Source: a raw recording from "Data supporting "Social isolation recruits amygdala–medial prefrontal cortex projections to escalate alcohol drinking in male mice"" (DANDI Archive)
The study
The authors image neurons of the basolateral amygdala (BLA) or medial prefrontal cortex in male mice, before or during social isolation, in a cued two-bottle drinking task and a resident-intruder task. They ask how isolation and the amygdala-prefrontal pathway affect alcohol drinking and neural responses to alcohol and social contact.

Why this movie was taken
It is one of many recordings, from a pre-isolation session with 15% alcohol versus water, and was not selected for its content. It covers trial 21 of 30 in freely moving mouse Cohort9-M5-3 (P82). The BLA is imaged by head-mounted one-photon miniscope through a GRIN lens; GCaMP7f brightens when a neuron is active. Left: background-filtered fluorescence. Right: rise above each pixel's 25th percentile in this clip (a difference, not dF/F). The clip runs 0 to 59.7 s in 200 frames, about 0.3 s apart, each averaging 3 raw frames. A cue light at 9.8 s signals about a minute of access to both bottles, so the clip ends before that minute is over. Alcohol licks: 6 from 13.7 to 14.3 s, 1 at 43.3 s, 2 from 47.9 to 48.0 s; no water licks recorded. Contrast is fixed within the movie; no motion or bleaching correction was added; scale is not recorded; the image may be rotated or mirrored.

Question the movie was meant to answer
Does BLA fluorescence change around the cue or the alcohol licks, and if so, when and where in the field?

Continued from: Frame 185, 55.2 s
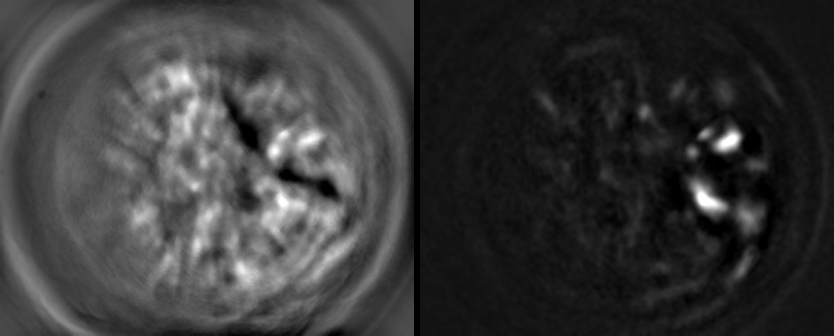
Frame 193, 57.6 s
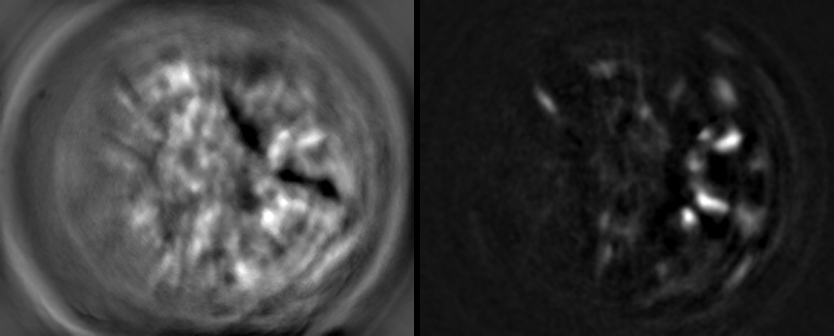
Another BLA neuron probably joins the local activity below the vessel's lower arm, seven to ten seconds after the last lick. A compact spot on the centre-facing side of the bright neuron is barely visible at 55.5 s, clear by 56.1 s and climbs steadily to 57.6 s, as calcium would during repeated firing. It lies about a cell's width from the small site that was active near 38 s, so it is probably a different cell. The bright neuron and the ring's rim-side cell ease only slightly, and a patch in the upper field slowly strengthens.

Near the vessel bend, the small spot dims as a new compact spot rises between it and the lower arm, distinct by 57.3 s. Its gain is far larger than the slight tissue shift could produce, so a neighbouring cell is probably taking over. On the opposite side of the field, the elongated patch brightens at about 57.3 s, and the elongated spot toward the centre that was active before the cue begins to return from 57.0 s. Both look like renewed local firing. The delay makes a direct taste response unlikely.

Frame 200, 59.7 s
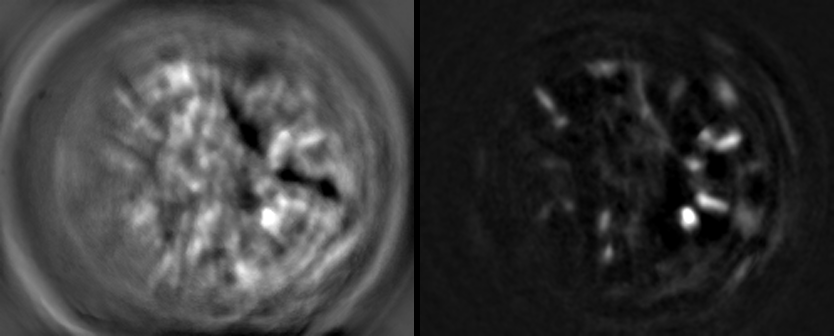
Activity below the vessel's lower arm is passing to the neuron that joined near 56 s. Its compact spot climbs from 57.6 s until it is the brightest site in the field and stands out in the filtered fluorescence too, probably through repeated firing, while its elongated neighbour dims gradually. In the ring, the rim-side cell eases as its vessel-side partner recovers slightly. Two small lower-centre spots are clear by 58.2 s and persist; both sites were active before the cue, so the same cells are probably firing again. Another spot appears beside the elongated patch on the opposite side by 58.5 s. The line strengthening along the vessel's upper arm suggests a slight tissue shift, but the compact spot near the bend is too bright to be explained by it.

Nearly 12 s after the last lick, this looks like ongoing turnover. Across the trial, the BLA shows no population-wide response to cue or licks. The central neuron began to rise before the cue, and the cells recruited just after the first bout also fired without drinking, so only repeated trials could separate a weak response from chance or movement.

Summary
The basolateral amygdala (BLA) is mostly excitatory principal neurons restrained by local interneurons. GCaMP7f reports their recent firing through calcium. Here, a small, changing set of probable neurons was active while most of the field stayed quiet. One cell beside the vessel was already bright at 0 s and faded over many seconds; others switched on before the cue, most densely between about 6 and 9 s. One central site rose from 9.3 s, just before the 9.8 s cue, to 11.7 s. Three sites rose before the first bout, from about 11 to 13 s, and others near the vessel's upper arm and bend started from 14.4 to 15.9 s, as licking ended and just after. Longer activity followed without drinking: the bend neuron peaked near 23 s, and a partial ring built up from about 25 to 29 s and faded slowly. Ring and lower-arm cells rose again in the two to three seconds before the 43.3 s lick, some stepped up before 47.9 s, and activity then passed between neighbours until 59.7 s. Several sites fired more than once. Small sideways brain shifts produced the streaks near 30, 42 and 48 s, but not the compact sites.

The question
The movie answers this partly. BLA fluorescence changes locally throughout, with no population-wide response to cue or licks; new sites do not switch on more often after the cue or licks than at other times in the clip. The central site nearest the cue starts half a second before it. The best alcohol candidates are an upper-field site, starting about 0.7 s after the first lick and again 0.8 s after the 43.3 s lick, and the bend neuron, starting 1.6 to 1.8 s after the last licks of the first and final bouts. Yet the first also fires near 28 s and not after the final licks, and the second fires at other times without drinking, so chance remains a good explanation. Ring, lower-arm and upper-arm cells that rise before licks suit approach, anticipation or movement; taste did not start them. One trial without water licks, position data or motion correction cannot establish causation or alcohol specificity.

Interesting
Neighbouring sites often trade activity: the ring's vessel-side cell falls as its rim-side partner rises from about 51 to 55 s. Local inhibition could produce this, but independent firing is enough, since the falling cell only needs to stop. Confidence is low to moderate. Source extraction and comparison with time-shuffled traces would test it; silencing interneurons would test the mechanism.

Transients here rise quickly and fade slowly, with a median half-time of about 4.5 s, and many isolated sites follow smooth, similar declines. In other work GCaMP7f can fade by half in about 0.3 s [PMC10060165]. Firing may taper slowly, or calcium may clear slowly, for instance because of the indicator's expression level; a long glow alone, such as the ring's, therefore does not prove sustained firing. Confidence is moderate. Simultaneous electrophysiology could separate these.

The strongest changes cluster around the vessel bend and nearby rim. This may be a local ensemble, but uneven focus or indicator expression could also create it. Confidence is low. Registered data across all 30 trials, with an activity-independent reference signal, would show whether the same cells recur there and whether their timing follows cue or licks.

